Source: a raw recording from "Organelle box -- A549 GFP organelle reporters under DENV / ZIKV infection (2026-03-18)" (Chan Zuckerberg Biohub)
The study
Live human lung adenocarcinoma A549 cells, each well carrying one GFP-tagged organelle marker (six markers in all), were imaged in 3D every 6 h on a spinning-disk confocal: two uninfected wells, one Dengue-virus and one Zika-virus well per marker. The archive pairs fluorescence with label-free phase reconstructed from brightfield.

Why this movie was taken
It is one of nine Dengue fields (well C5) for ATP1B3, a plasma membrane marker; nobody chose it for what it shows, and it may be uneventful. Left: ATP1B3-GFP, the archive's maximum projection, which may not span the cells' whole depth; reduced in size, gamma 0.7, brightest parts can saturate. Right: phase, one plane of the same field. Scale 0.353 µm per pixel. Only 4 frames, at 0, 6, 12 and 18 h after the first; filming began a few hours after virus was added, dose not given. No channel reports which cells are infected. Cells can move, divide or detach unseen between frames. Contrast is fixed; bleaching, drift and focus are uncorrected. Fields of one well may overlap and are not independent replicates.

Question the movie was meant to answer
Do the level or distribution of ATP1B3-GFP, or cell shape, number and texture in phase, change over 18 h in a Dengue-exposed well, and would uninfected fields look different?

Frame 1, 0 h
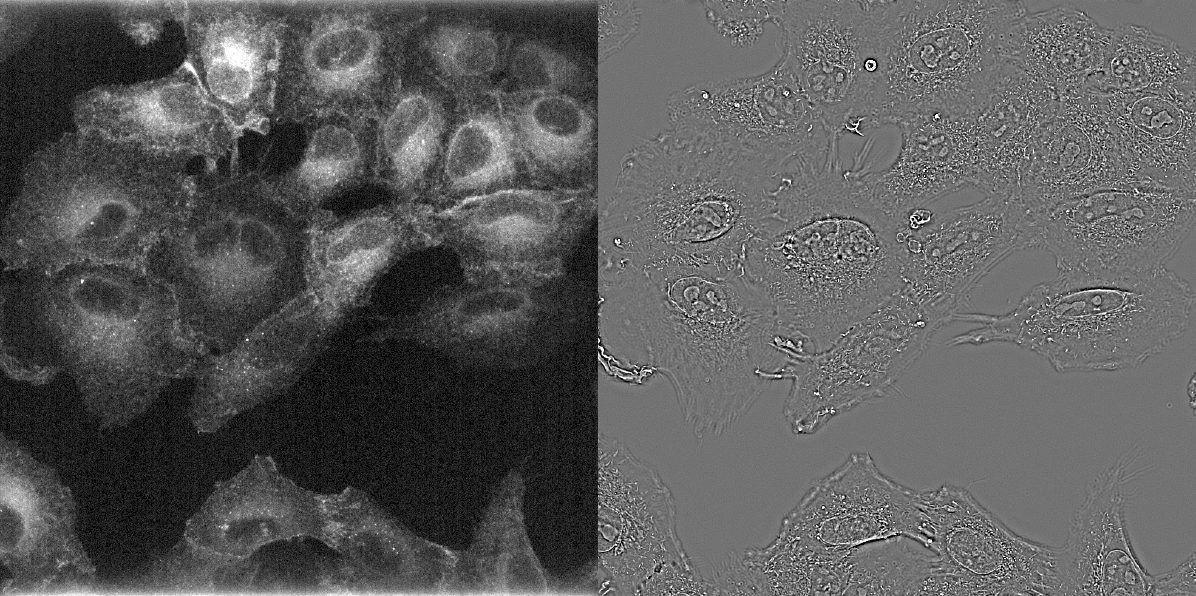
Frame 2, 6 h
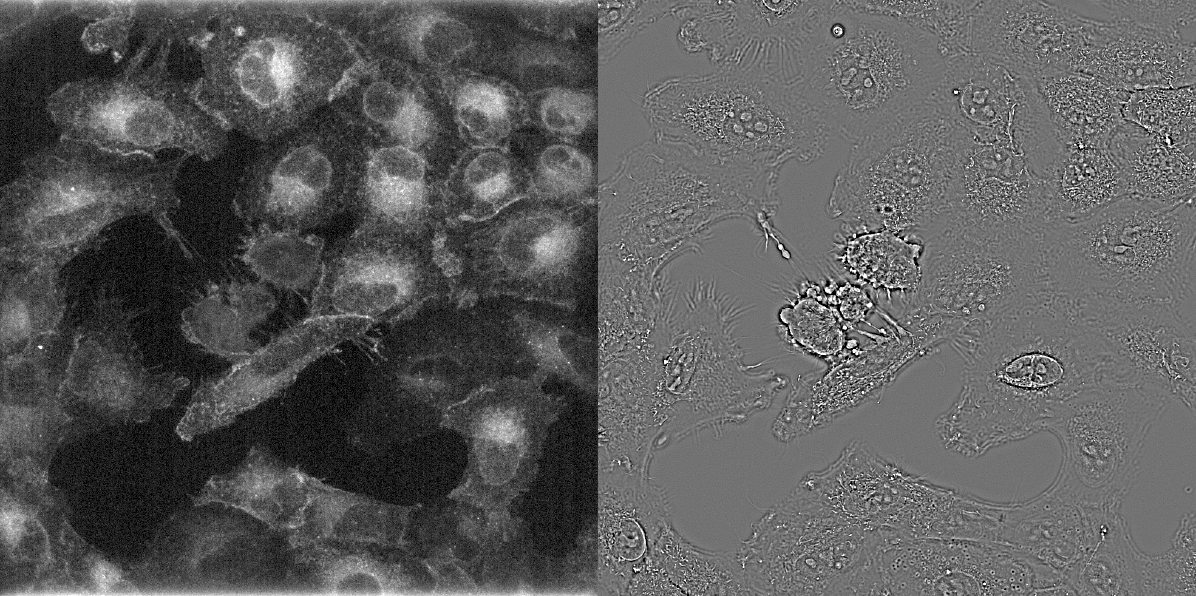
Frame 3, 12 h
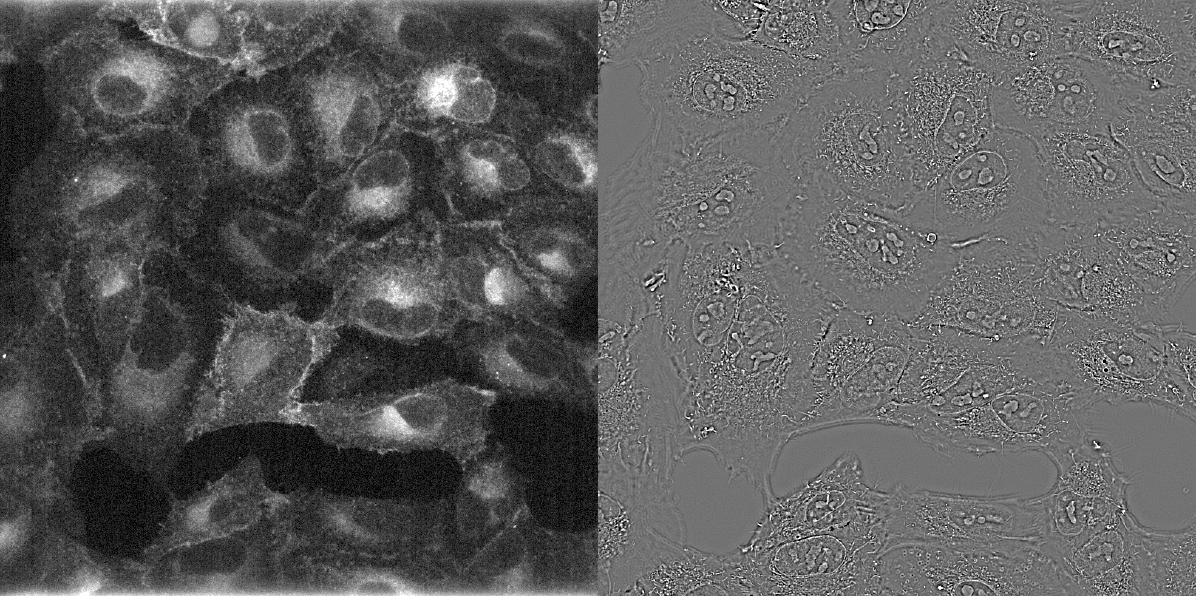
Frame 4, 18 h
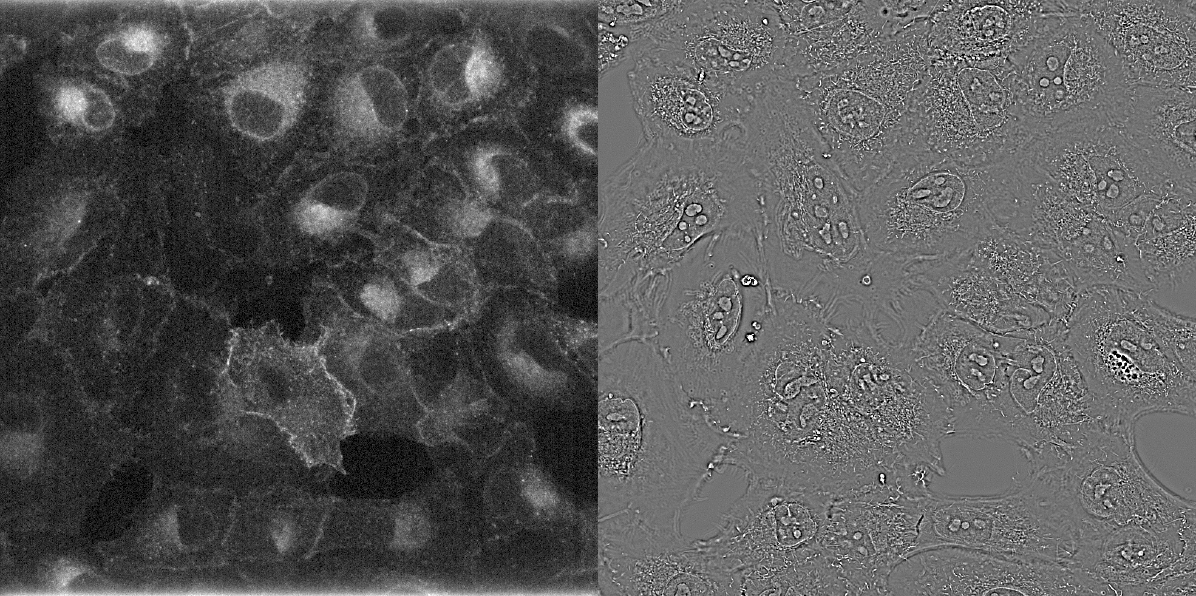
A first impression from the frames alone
ATP1B3 pools become compact and one-sided by 12 h and stay small at 18 h. Frames show the broad juxtanuclear haze giving way in many cells to a tight pool against one side of the nucleus. Earlier measurements give a typical pool of about 136, 116, 88 and 99 µm² at 0, 6, 12 and 18 h. A second field of the Dengue well follows the same course, while four uninfected fields stay at about 115-155 µm² from 12 h. Known biology: flaviviruses gather ER into perinuclear replication compartments, and β subunits assemble with α in the ER. Inference: pump subunits may be held in remodelled ER, or the Golgi may have condensed. Only one Dengue well exists and infected cells are unmarked, so a density or well effect remains possible.

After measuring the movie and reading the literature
Sodium-pump marker pools shrink in virus-exposed wells
In the Dengue-exposed well, the GFP-tagged sodium-pump subunit inside about half of the sampled lung cells (17 of 33) forms a small, well-defined patch beside the nucleus by 12-18 hours, as in 5 of 11 Zika-exposed and 0 of 22 uninfected cells; this resembles the membrane compartments these viruses are known to build, but no virus or organelle stain tests that.

Limits first. No stain shows which cells are infected or which organelle holds the GFP, and there is one well per virus. One test came out against the proposed mechanism: pools in virus-exposed fields hold less GFP over time, not more.

ATP1B3, the beta-3 subunit of the sodium pump, serves here as a plasma membrane marker, yet much of the GFP lies beside the nucleus. In the main field the broad haze gives way in some cells to a smaller, well-defined patch by 12 h. In crops drawn at random at 12-18 h I scored a compact patch in 17 of 33 Dengue (4/11 in the main field), 5 of 11 Zika and 0 of 22 uninfected detections; at 0 h 1/15, 0/5 and 1/10. Blinding was imperfect.

Median pool area in the main field is 145, 142, 108 and 105 µm² over the four times. A second Dengue field falls from 126 to 80-85; a third does not fall (106 to 126). Zika falls from 130 to 63-65. Two uninfected fields are at 135-152 at 12-18 h, but one dips to 85 at 6 h, so only the late difference is reliable. Pools are one-sided in uninfected cells too, so that part of the title is not specific.

Could the processing have produced it? The film is a maximum projection that may miss part of the depth, reduced in size, with gamma. Gamma was inverted before measuring and saturation is at most 0.17%. Added dimming and noise and blur do not reproduce the difference, GFP texture does not drop, and pool area is unrelated to crowding. A projection cannot tell a truly smaller pool from one that has changed shape or moved in depth; cell flattening confined to virus wells could contribute. This was not testable without the z-stack.

The nearest opened paper, PMC8699624, describes Zika and, more slowly, Dengue condensing ER into a compact compartment beside a concave nucleus; PMC10754076 filmed perinuclear ER clusters of 50-300 µm². Place, size and virus order agree, so I put this explanation at 65% (inference). Loss of the surrounding haze as GFP supply falls is the main rival, since whole-cell GFP drops in virus fields only. Retention of the pump in remodelled ER is possible but unlikely on present evidence.

What is left as new is modest: an ATP1B3-GFP pool that becomes smaller in these virus-exposed A549 wells. Replicate wells stained for dsRNA or NS3, calnexin, GM130 and surface ATP1B3 would decide.

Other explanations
1. Golgi/TGN pool left visible as ER and peripheral signal falls, i.e. lower synthesis or supply of ATP1B3-GFP without membrane condensation: about 18%. For: pool GFP, peak and whole-cell GFP all fall in virus fields. Against: artificial uniform dimming does not shrink pools, so the loss would have to be from the haze in particular. True Golgi compaction has little support: Golgi was reported expanded or dispersed in infected cells (PMC8648732; PMC13517270).
2. Well, handling or general stress effect: about 13%. Virus and well are fully confounded. Against: two virus wells move the same way from 0 h medians like the controls, and two uninfected wells agree at 12-18 h.
3. Crowding: about 2%. Area does not track cover (rho about 0 in each group) and Dengue is lower in each cover bin, 99 vs 145, 93 vs 131, 105 vs 148 µm².
4. Bleaching, focus, display, segmentation: about 2%. Dimming to 65% with noise leaves 131-147 µm². Blur changes uninfected pools to 130-163 and leaves D3 at 106-118 and Zika at 64-84; GFP fine texture is steady in D3 (0.105-0.116), DENV_0, DENV_7 and controls, and rises in Zika (0.110 to 0.136). Crops shrunk 0.8-fold are detected as smaller (99-117).

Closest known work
Nearest: PMC8699624 (passages opened). Zika gathers ER into a compact compartment beside the nucleus (23% of infected cells at 12 h, 79% at 24 h), nucleus concave; Dengue similar but slower. Same: shape, place, virus order. Differs: SNB19 cells, stained virus and ER. Left as new: only that an ATP1B3-GFP pool changes in A549 wells given these viruses.
PMC10754076 (passages opened): live perinuclear main replication compartments, 50-300 µm², Zika and Dengue; engineered ER marker in HeLa.
PMC13517270 (passages opened): Zika NS3 builds a similar compartment with ER and Golgi.
PMC10766649 (passages opened): Zika gathers ER and cytoskeleton around the nucleus through SUN2/NS1.
PMC9640912 (passages opened): live Dengue ER reporter; perinuclear ER signal rises, whereas ATP1B3-GFP per pool falls here.
PMC8648732 (passages opened): Golgi expands in Dengue/Zika infection.
PMC7363852 (passages opened): pump inhibitors block Zika; passages retrieved did not show pump localisation.
PMC8192048, PMC7073107 (abstracts only): pump maturation in ER; ER retention of the beta subunit in hypercapnia, not viral.
Searches in checks found no report of ATP1B3 relocalising in Dengue or Zika infection.

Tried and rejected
First segmentation picked up membrane slivers (D3 0 h 61 µm²) and was replaced by one with a minimum width. Edge gradient did not separate conditions. Phase crops showed granular texture near pools with no distinct counterpart, and similar granules in uninfected cells. Accumulation of GFP in pools was tested and came out negative. Not done: tracking across 6 h gaps, measuring one-sidedness, indentation or surface GFP, other fields (five-movie limit), the raw z-stack (not available).

